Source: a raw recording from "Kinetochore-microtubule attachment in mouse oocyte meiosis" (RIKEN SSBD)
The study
The authors ask how the stability of kinetochore-microtubule attachments is regulated in space and time during meiosis I in mouse oocytes, including the roles of Aurora B/C kinases and PP2A phosphatase.

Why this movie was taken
It is one of several recordings of oocytes expressing different PP2A regulatory subunits (PR72, B55, B56), each fused to three mEGFPs, apparently to compare where they localise. It was not selected for what it shows. Left panel: confocal fluorescence, maximum projection of 17 planes 1.5 µm apart; green is the PR72 fusion, magenta is H2B-mCherry (chromosomes). Right panel: transmitted light, middle plane only. Each panel is 30 µm wide (0.068 µm per pixel in the original). 60 frames, about 15 min apart, 0 to 887 min from the first frame; the stage at the first frame is not recorded. No drug treatment is mentioned; the strain is not given. Kinetochores and microtubules have no marker of their own, and the projection loses depth. Whole-field jumps are probably microscope re-centring. Images are smoothed, gamma 0.8, with one fixed contrast per channel, so weak green may be mostly background; bleaching is uncorrected.

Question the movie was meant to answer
Where is the PR72 fusion relative to the chromosomes during oocyte meiosis, and does this change over time?

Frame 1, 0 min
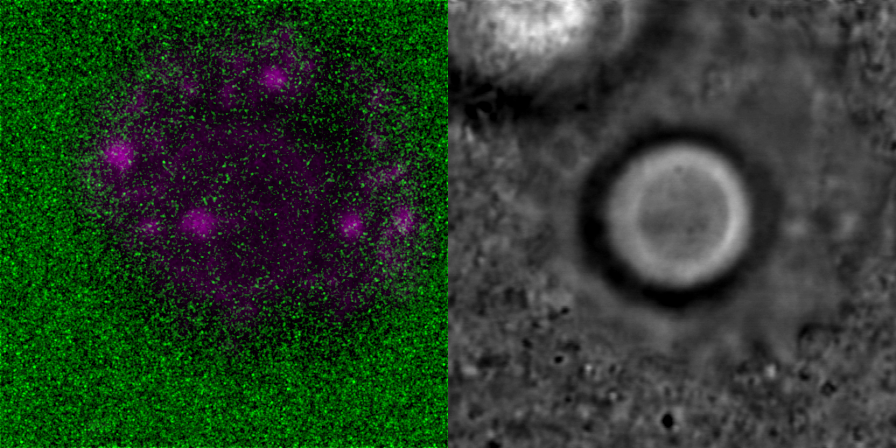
This is a fully grown mouse oocyte, still arrested in meiotic prophase I with its nucleus, the germinal vesicle, intact. Transmitted light shows the large, smooth, spherical nucleolus, about 10 µm across, inside clear nucleoplasm that excludes the granular cytoplasm. H2B-mCherry marks decondensed chromatin, with several brighter clumps, probably clustered pericentromeric heterochromatin, near the nuclear edge and at the nucleolus. A thin, faint chromatin rim also outlines most of the nucleolus, while much chromatin still lies away from it. Such a rim develops as mouse oocytes complete growth (PMC11503394), so this nucleolus is probably at least partly surrounded.

Normally, Cdk1 activation breaks down the nuclear envelope, chromosomes condense into bivalents, and a spindle assembles without centrosomes. Over several hours the bivalents align, and homologues separate as a polar body is extruded. Aurora B/C phosphorylates kinetochore proteins and destabilises microtubule attachments; PP2A opposes this, and its regulatory subunit determines where it acts. In other work, B56 brings PP2A to centromeres and kinetochores (PMC7072534). The experiment asks whether PR72 also goes to chromosomes.

At present the PR72 fusion is mainly cytoplasmic: its grainy signal is clearly weaker across the nucleus and not concentrated on the chromatin clumps. The intact envelope probably maintains that exclusion, so this frame cannot say whether PR72 can bind chromosomes. Envelope breakdown will give it access. The weak signal left over the nucleus may be background or out-of-plane cytoplasm.

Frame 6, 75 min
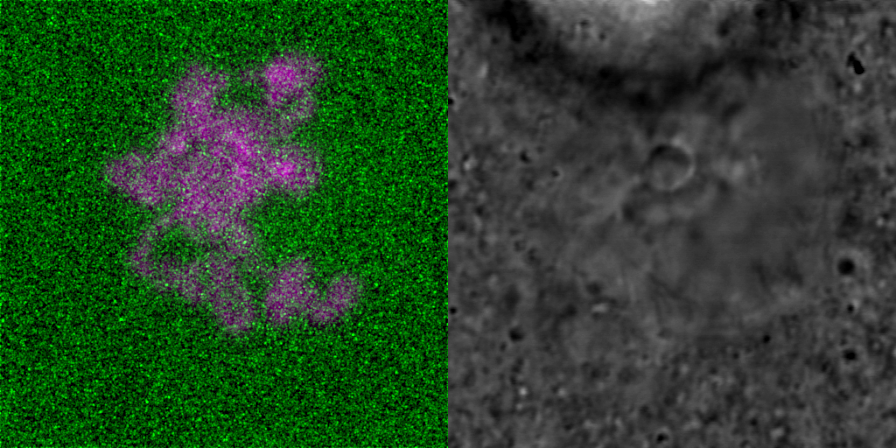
The oocyte has resumed meiosis: its germinal vesicle broke down in the last 15 minutes of this interval. At 60 min the nuclear outline and large nucleolus were still intact. Now the nucleolus is gone and the sharp outline has broken up, with only faint arcs, probably ruptured envelope, bounding a smooth, granule-poor area where organelles have not yet moved in. A ring about 3 µm wide may be a nucleolar remnant. Cdk1 probably drove this abrupt step by phosphorylating lamins, nuclear pore and nucleolar proteins.

Chromatin had already begun gathering into thicker masses before breakdown, by about 45–60 min. H2B-mCherry now marks brighter, connected clumps, consistent with condensing bivalents crowding together; individual bivalents and any spindle cannot be resolved.

With the barrier gone, the PR72 fusion has filled the former nuclear space to roughly the cytoplasmic level, supporting envelope-dependent exclusion. It can now reach the chromosomes, yet shows no clear enrichment or foci on them. Weak or brief kinetochore binding could still be hidden by the noisy, projected signal.

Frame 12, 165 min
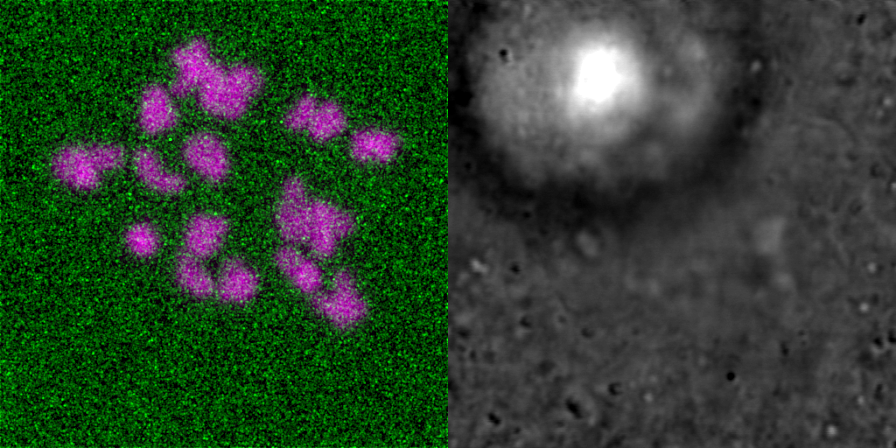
The oocyte has entered prometaphase: its connected chromatin has condensed into discrete bodies, which are now being spread apart. H2B-mCherry shows the mass drawing together by 90-105 min as bivalents separate at its margins. The central cluster then resolves, and by 150-165 min the chromosomes disperse over about 23 µm, leaving part of the centre open. Some of the bodies still overlap, so the 20 bivalents expected in mouse cannot be counted.

In other mouse oocyte studies, growing acentrosomal microtubules push bivalents outward onto a ball or early spindle. That probably drives the spreading here, though microtubules are unlabelled.

A thin, wavy boundary, probably ruptured envelope, bounds the former nucleus from 90 to 150 min and is largely lost by 165 min. The nucleolar remnant is no longer recognisable after 90 min.

The PR72 fusion stays diffuse, without foci on the separated chromosomes. This weakens the idea of strong chromosomal recruitment, though weak binding could remain hidden.

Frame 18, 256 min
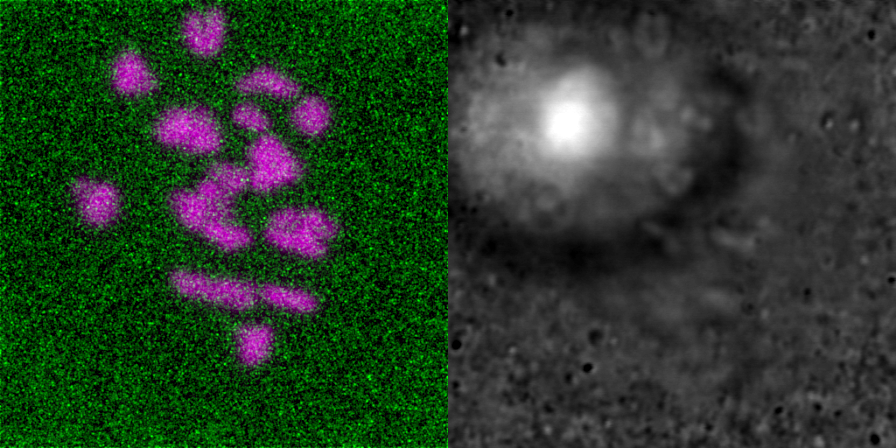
The oocyte remains in prometaphase, about three hours after envelope breakdown, with its bivalents rearranging but not yet forming a plate. From 180 to 210 min the chromosomes surround an open centre. In other mouse oocytes they form such a belt around the early microtubule ball, so a similar ball probably occupies this space. From 226 min chromosomes also lie across the centre, and by 256 min the set has changed from about 24 by 18 µm to about 17 by 24 µm, with its long axis turned. This could reflect early spindle elongation, but a belt rotating in the projection would look similar.

Several bodies near one edge become narrow rods, 4–6 µm long, by 226–256 min. Microtubules may be stretching bivalents from their kinetochores, although end-to-end overlap or a turned bivalent could also explain them.

The PR72 fusion still forms no foci on chromosomes, including the well-separated ones, so stable centromere enrichment looks less likely.

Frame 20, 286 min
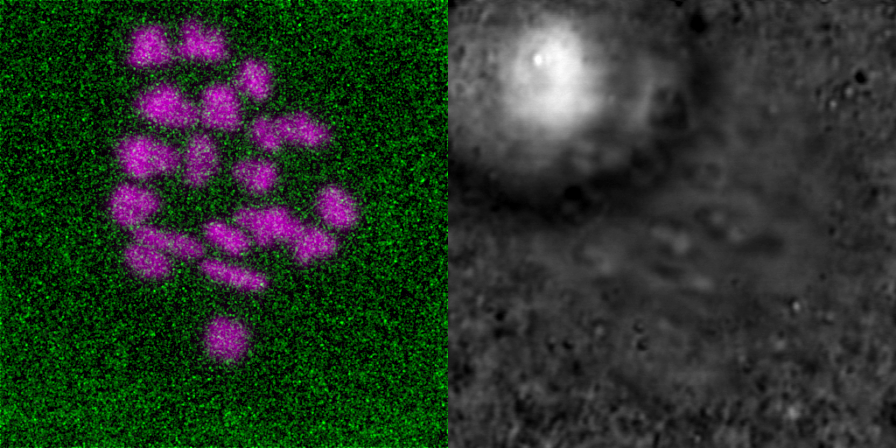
The oocyte is still in prometaphase, with its bivalents moving and re-sorting but not yet forming a plate. The chromosome set stays about 23 by 17 µm, but its arrangement has opened into about 19 bodies, some touching. This is close to the 20 bivalents expected and suggests homologues are still paired. Outlying chromosomes appear on different sides at 256 and 271 min, and neither is as isolated by 286 min. Microtubules and motors may be drawing them inward, although 15-min gaps prevent tracking them with certainty.

The narrow rods lie roughly across the set's long axis, and similarly oriented streaks appear in the smooth transmitted-light zone. If these are bivalents under tension, the spindle axis may run across the set, so the earlier suggestion of elongation along its length now looks less likely.

The PR72 fusion still forms no foci on chromosomes. Its signal is slightly weaker among them than in some surrounding cytoplasm, which could reflect mild spindle exclusion or uneven signal.

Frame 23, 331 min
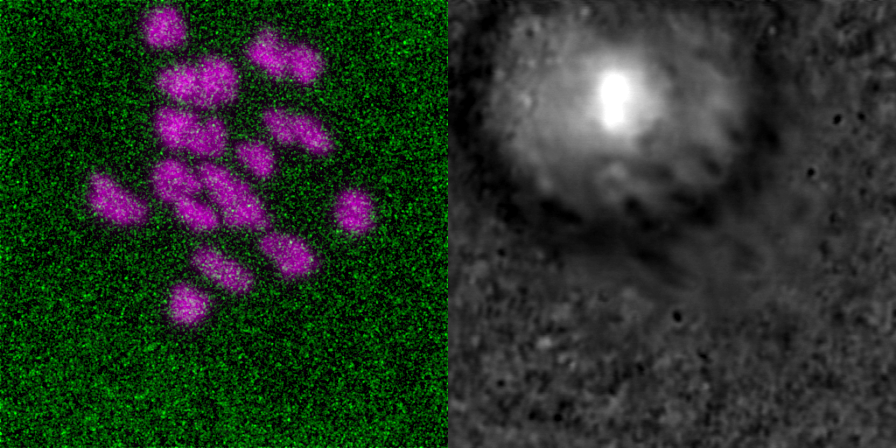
The bivalents are now being stretched along a shared axis, although the oocyte is still in prometaphase about four and a half hours after envelope breakdown. At 301 min only some were rods. By 316 min many have become tilted rods, 4-6 µm long and roughly parallel, and they remain so at 331 min. This supports the earlier reading that the spindle axis runs across the set, and suggests a bipolar spindle pulling homologous kinetochores in opposite directions while chiasmata resist. Tilted streaks in the transmitted-light zone at 316 min mostly coincide with H2B-marked rods, so they are probably chromosomes and give no separate evidence for spindle fibres. Some apparent rods may still be overlapping neighbours.

Alignment remains incomplete: one bivalent stays apart on one flank, and another body separates from the opposite flank by 331 min, about 16 µm away. They may lie nearer the poles, with attachments still being corrected.

The PR72 fusion forms no foci on these stretched bivalents and stays slightly weaker among them, so kinetochore tension brings no visible recruitment.

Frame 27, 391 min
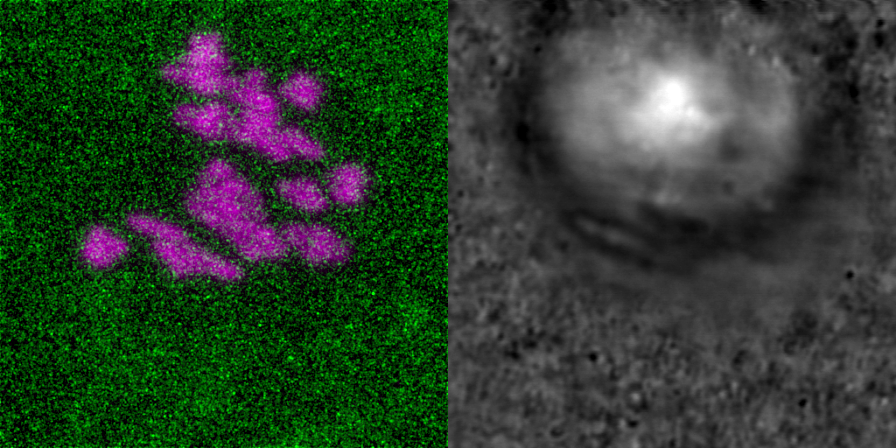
The oocyte is still in prometaphase more than five hours after envelope breakdown, but its bivalents are drawing closer together. Across the rods the set narrows from about 20 to 18 µm. Along the rods, the presumed spindle axis, it stays near 19-20 µm until 376 min and then shortens to about 17 µm by 391 min, so alignment improves modestly, though a tilt in depth could contribute. The shared tilt of the rods becomes shallower between 346 and 376 min, probably as the spindle, or the whole oocyte, turns.

Many bivalents remain rod-like, as expected under bipolar pulling, although the 9-10 µm strand seen from 376 min is probably two bodies end to end. Round bodies persist on opposite flanks, about 17 µm apart; they may lack biorientation or be seen end-on.

One transmitted-light streak matches the H2B-marked strand at 376 and 391 min, so it too is chromosomal.

The PR72 fusion still shows no chromosomal foci, so prolonged, incomplete alignment brings no visible recruitment.

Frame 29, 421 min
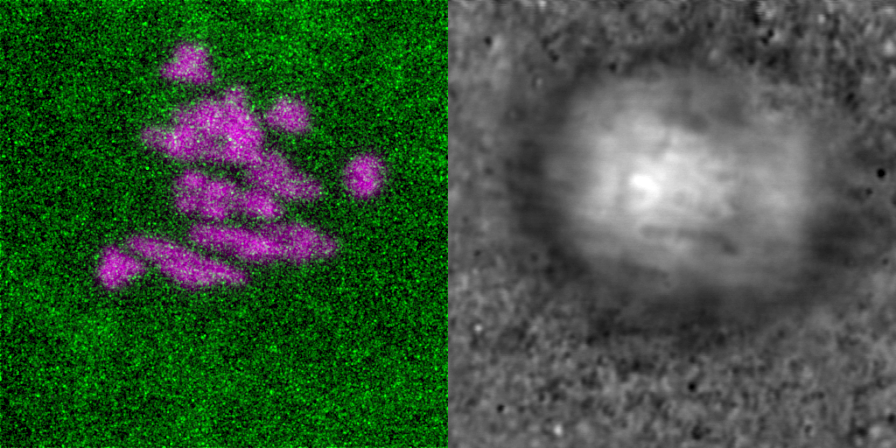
The oocyte is still in prometaphase nearly six hours after envelope breakdown, and its bivalents are re-sorting without a net gain in alignment: the set stays about 17-18 µm both along the rods and across them. One round body on each flank remains out, still about 17 µm apart. They may lie toward the spindle poles and not yet be stably bioriented, but no pole can be located: the bright disc around the chromosomes is mainly an out-of-focus refractile body, probably an injection droplet, that has drifted over them. A neighbour of one outlier seems to move inward by 2–3 µm and join the central group, suggesting that congression proceeds one bivalent at a time, though overlap makes this uncertain.

The long strand resolves into separate bodies at 406 min, supporting the end-to-end reading. By 421 min several bodies again form long rods, nearly parallel to each other but about 30° off the line between the two flank bodies. A transmitted-light streak matches one, so it is chromosomal.

The PR72 fusion remains diffuse, weaker among the chromosomes and without foci, even on the isolated outliers, where attachment correction might be expected.

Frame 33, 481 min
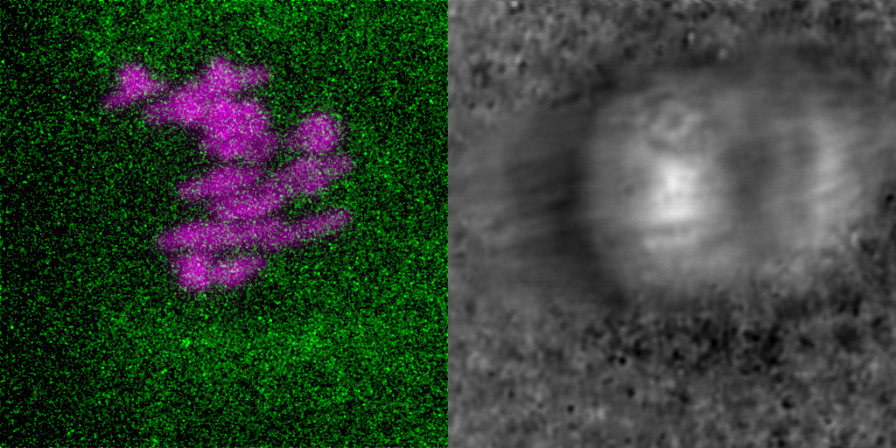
The oocyte is still in prometaphase, nearly seven hours after envelope breakdown; its spindle is probably rotating as alignment improves slightly. The rods turn together by about 25°, and the outer bodies shift in the same sense, so part of the apparent inward movement is rotation. Along the rods' new axis, the formerly isolated flank body still ends about 3 µm nearer the set, suggesting congression, although its identity is uncertain. The 13-µm strand is probably several bivalents overlapping. No homologue separation is visible.

By 481 min, fine transmitted-light streaks roughly follow the rods beyond the chromosomes on both sides. No H2B-mCherry lies there in any projected plane, so these are not chromosomes and are better evidence for spindle fibres than the earlier streaks.

The PR72 fusion remains without chromosomal foci. At 481 min its signal falls sharply beyond one spindle end, perhaps because that end has neared the oocyte edge, but no cortex is visible and uneven imaging is possible.

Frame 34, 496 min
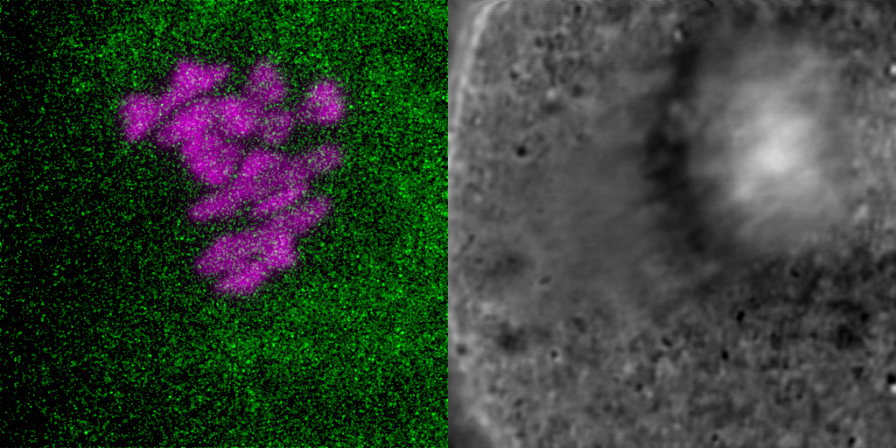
The oocyte is still in prometaphase, about seven hours after envelope breakdown, and its spindle, or the whole oocyte, is turning with little gain in alignment. The rods tilt a further 15-20°, the line joining the two flank bodies swings in the same sense, and the transmitted-light streaks now share the new tilt. Along the rods' axis those bodies stay about 12 µm apart, so this is mostly rotation, not congression. The 13-µm strand is gone, replaced by shorter rods, supporting the overlap reading; nothing indicates homologue separation.

The oocyte's curved edge is now visible about 7 µm beyond the nearest chromosomes, supporting the idea that one spindle end lies near the cortex. Spindle migration is possible, but the edge could have been just out of view at 481 min.

The PR72 fusion still forms no chromosomal foci. Its drop towards this edge probably reflects thinner cytoplasm in the projection, not local depletion.

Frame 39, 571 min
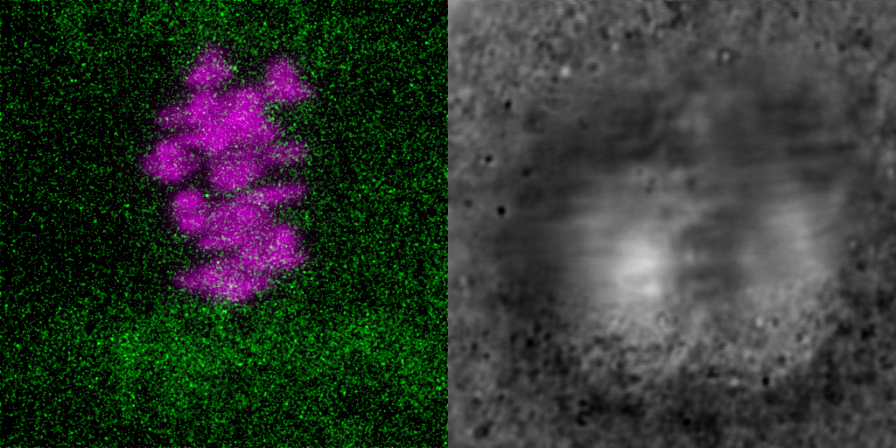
The bivalents first loosen, then congress clearly, so the oocyte is now in late prometaphase, about eight hours after envelope breakdown. By 526 min the set spreads to about 18 µm along the rods' axis and many bodies separate; it then shortens to about 16, 12 and finally 11 µm. Bodies from both flanks join a broad, still uneven plate about 17 µm long. Microtubule pulling and chromokinesins probably drive this, with more bivalents becoming bioriented. Rotation or tilting in depth could exaggerate both phases. Since the spreading reverses, it was not homologue separation.

The rods turn nearly perpendicular to the plate by 541 min. Parallel transmitted-light streaks extend beyond the chromosomes, supporting a bipolar spindle.

The oocyte edge leaves view without the chromosomes having approached it lastingly, weakening the earlier suggestion of migration there. The PR72 fusion's drop on that side also lessens, as expected if thin cytoplasm caused it. PR72 remains weaker around the chromosomes, without foci, so congression brings no visible recruitment.

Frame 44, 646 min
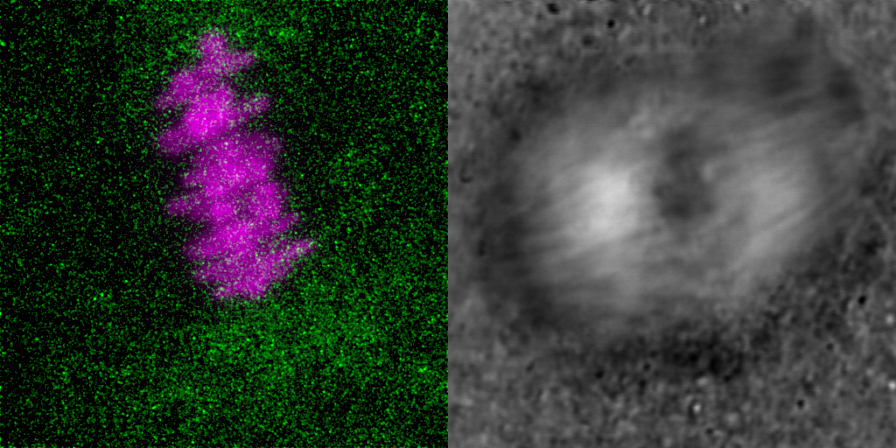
The oocyte has probably reached metaphase I, about nine and a half hours after envelope breakdown, with its bivalents held in a compact but still slightly ragged plate. Alignment is uneven: the plate is about 10 µm thick at 586 min and 11-12 µm at 601-631 min, with a rod projecting from one side at 601-631 min. By 646 min it is only about 9 µm thick and 18 µm across, with no body lying apart, although staggered bivalents still span about 12 µm along their own axis. Opposing kinetochore pulls probably balance better now, although a turn in depth could contribute and one frame cannot show stability. Homologues have not separated.

Between 631 and 646 min the rods, plate and transmitted-light streaks turn together by about 20°, so the whole spindle or oocyte rotated. The streaks now run on both sides of the plate, strengthening the case for a bipolar spindle; the bright oval around it is partly an out-of-focus droplet, so its outline need not be the spindle's.

The PR72 fusion remains weaker in and around the spindle, without chromosomal foci, so alignment brings no visible recruitment.

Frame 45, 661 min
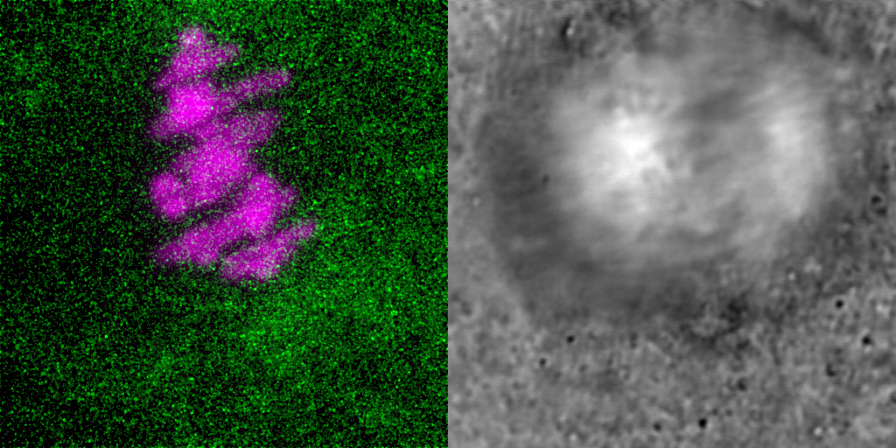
The bivalents loosen modestly from the compact plate, so metaphase I alignment at 646 min was not yet stable: the oocyte is in late prometaphase, or a metaphase with unsettled alignment. H2B-mCherry still marks one band about 17 µm across, but its thickness has grown from about 9 to 11 µm, and its span along the rods from about 12 to 14 µm. Gaps now separate several parallel rods, some 6-7 µm long and staggered, with a round body at one side. These are probably bivalents pulled from both ends but balanced at different positions, though long rods could be neighbours overlapping end to end.

A turn or shift in depth probably contributes: the dark central plate in transmitted light has broken into fainter streaks, so the middle plane now cuts the spindle differently. The chromosomes have not divided into two groups, so this is not homologue separation.

The PR72 fusion still forms no foci on the better-resolved rods or at their ends, and remains unevenly cytoplasmic.

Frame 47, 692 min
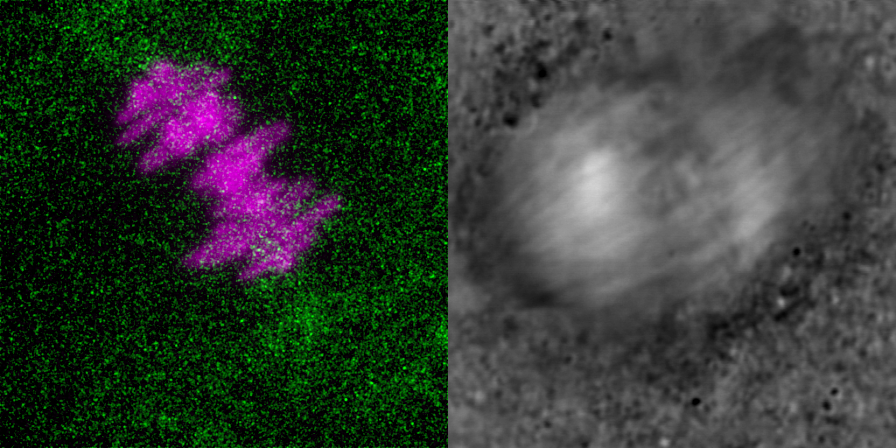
The bivalents tighten back into a plate, so the loosening at 661 min was at least partly reversible, and the oocyte is in late prometaphase or an unsettled metaphase I. The set shortens along the spindle axis from about 14 to 11 µm, mostly by 677 min, when the round side body is no longer separate and has probably joined the plate. By 692 min the plate has swung by about 25° while the rods turn by only 5-10°, so bivalents have probably slid past one another along the spindle rather than the spindle turning as a whole; tilt in depth could look similar. Transmitted-light streaks run on both sides of the plate, roughly along the rods, again consistent with a spindle lying near the middle plane.

A notch nearly divides the plate at 692 min, but it runs parallel to the rods. It therefore separates neighbouring bivalents rather than homologues, and anaphase has not begun more than ten hours after envelope breakdown.

The PR72 fusion remains weak over the spindle. Speckles over some chromosomes form no consistent foci and probably reflect noise or overlapping cytoplasm.

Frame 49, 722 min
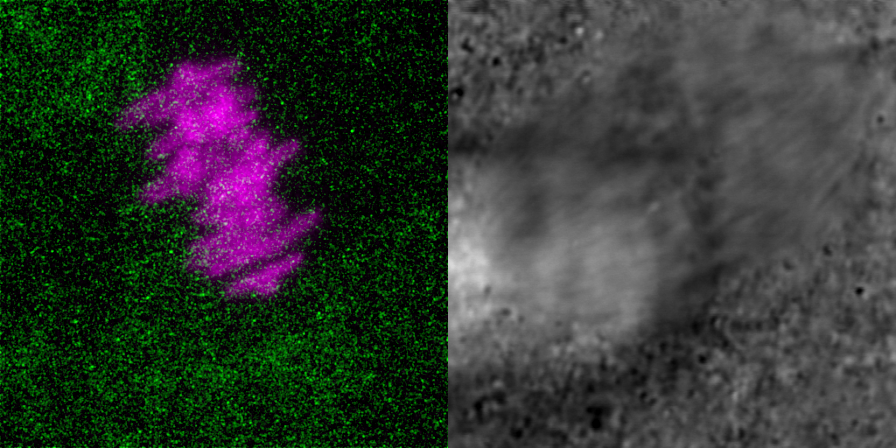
The bivalents remain in an unsettled metaphase-like plate, shifting locally without any net gain in alignment nearly 11 hours after envelope breakdown. The H2B-mCherry-marked set stays about 11 µm deep along the rods and 16-17 µm across. The notch has closed by 707 min, supporting its reading as a gap between neighbouring bivalents. At 722 min another gap separates a rod at one end of the plate. The plate turns about 15° but the rods only about 5°, so bivalents have probably slid relative to one another; tilting in depth could look similar.

In other mouse oocytes, anaphase I often starts earlier. Unstable attachments may be sustaining the spindle checkpoint here, although fusion overexpression or imaging could also delay it.

The bright transmitted-light patch shifts 9 µm without the chromosomes; it is probably an out-of-focus droplet, so its move does not show spindle elongation or migration. Fainter streaks remain on the side it has uncovered. The PR72 fusion remains cytoplasmic and weak over the spindle, without chromosomal foci.

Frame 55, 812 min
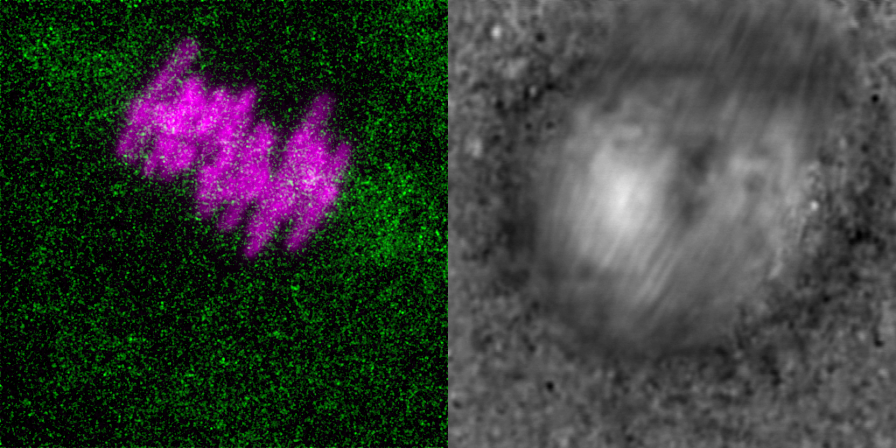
The spindle, or the whole oocyte, turns markedly, but homologues are still paired more than 12 hours after envelope breakdown. The rods keep their direction until 752 min, then begin to turn by 767 min. By 812 min the rods have swung by about 25-30° and the plate by about 40°, with the transmitted-light streaks following. Plate and rods are nearly perpendicular again, so bivalents have probably slid along the spindle, though tilt in depth could contribute.

Alignment does not hold: H2B-mCherry marks a compact set at 752-767 min, then a rod projects toward one pole at 797 min. It protrudes less by 812 min, when the set remains about 12 µm deep with staggered ends. A cleft at one end runs parallel to the rods, so it separates neighbouring bivalents. Persistent attachment errors may be delaying anaphase, but checkpoint activity is not measured.

Streaks beyond the chromosomes still support a spindle. The PR72 fusion is stronger in cytoplasm beside one plate end; nearby speckles over chromosomes probably reflect overlap, without consistent foci.

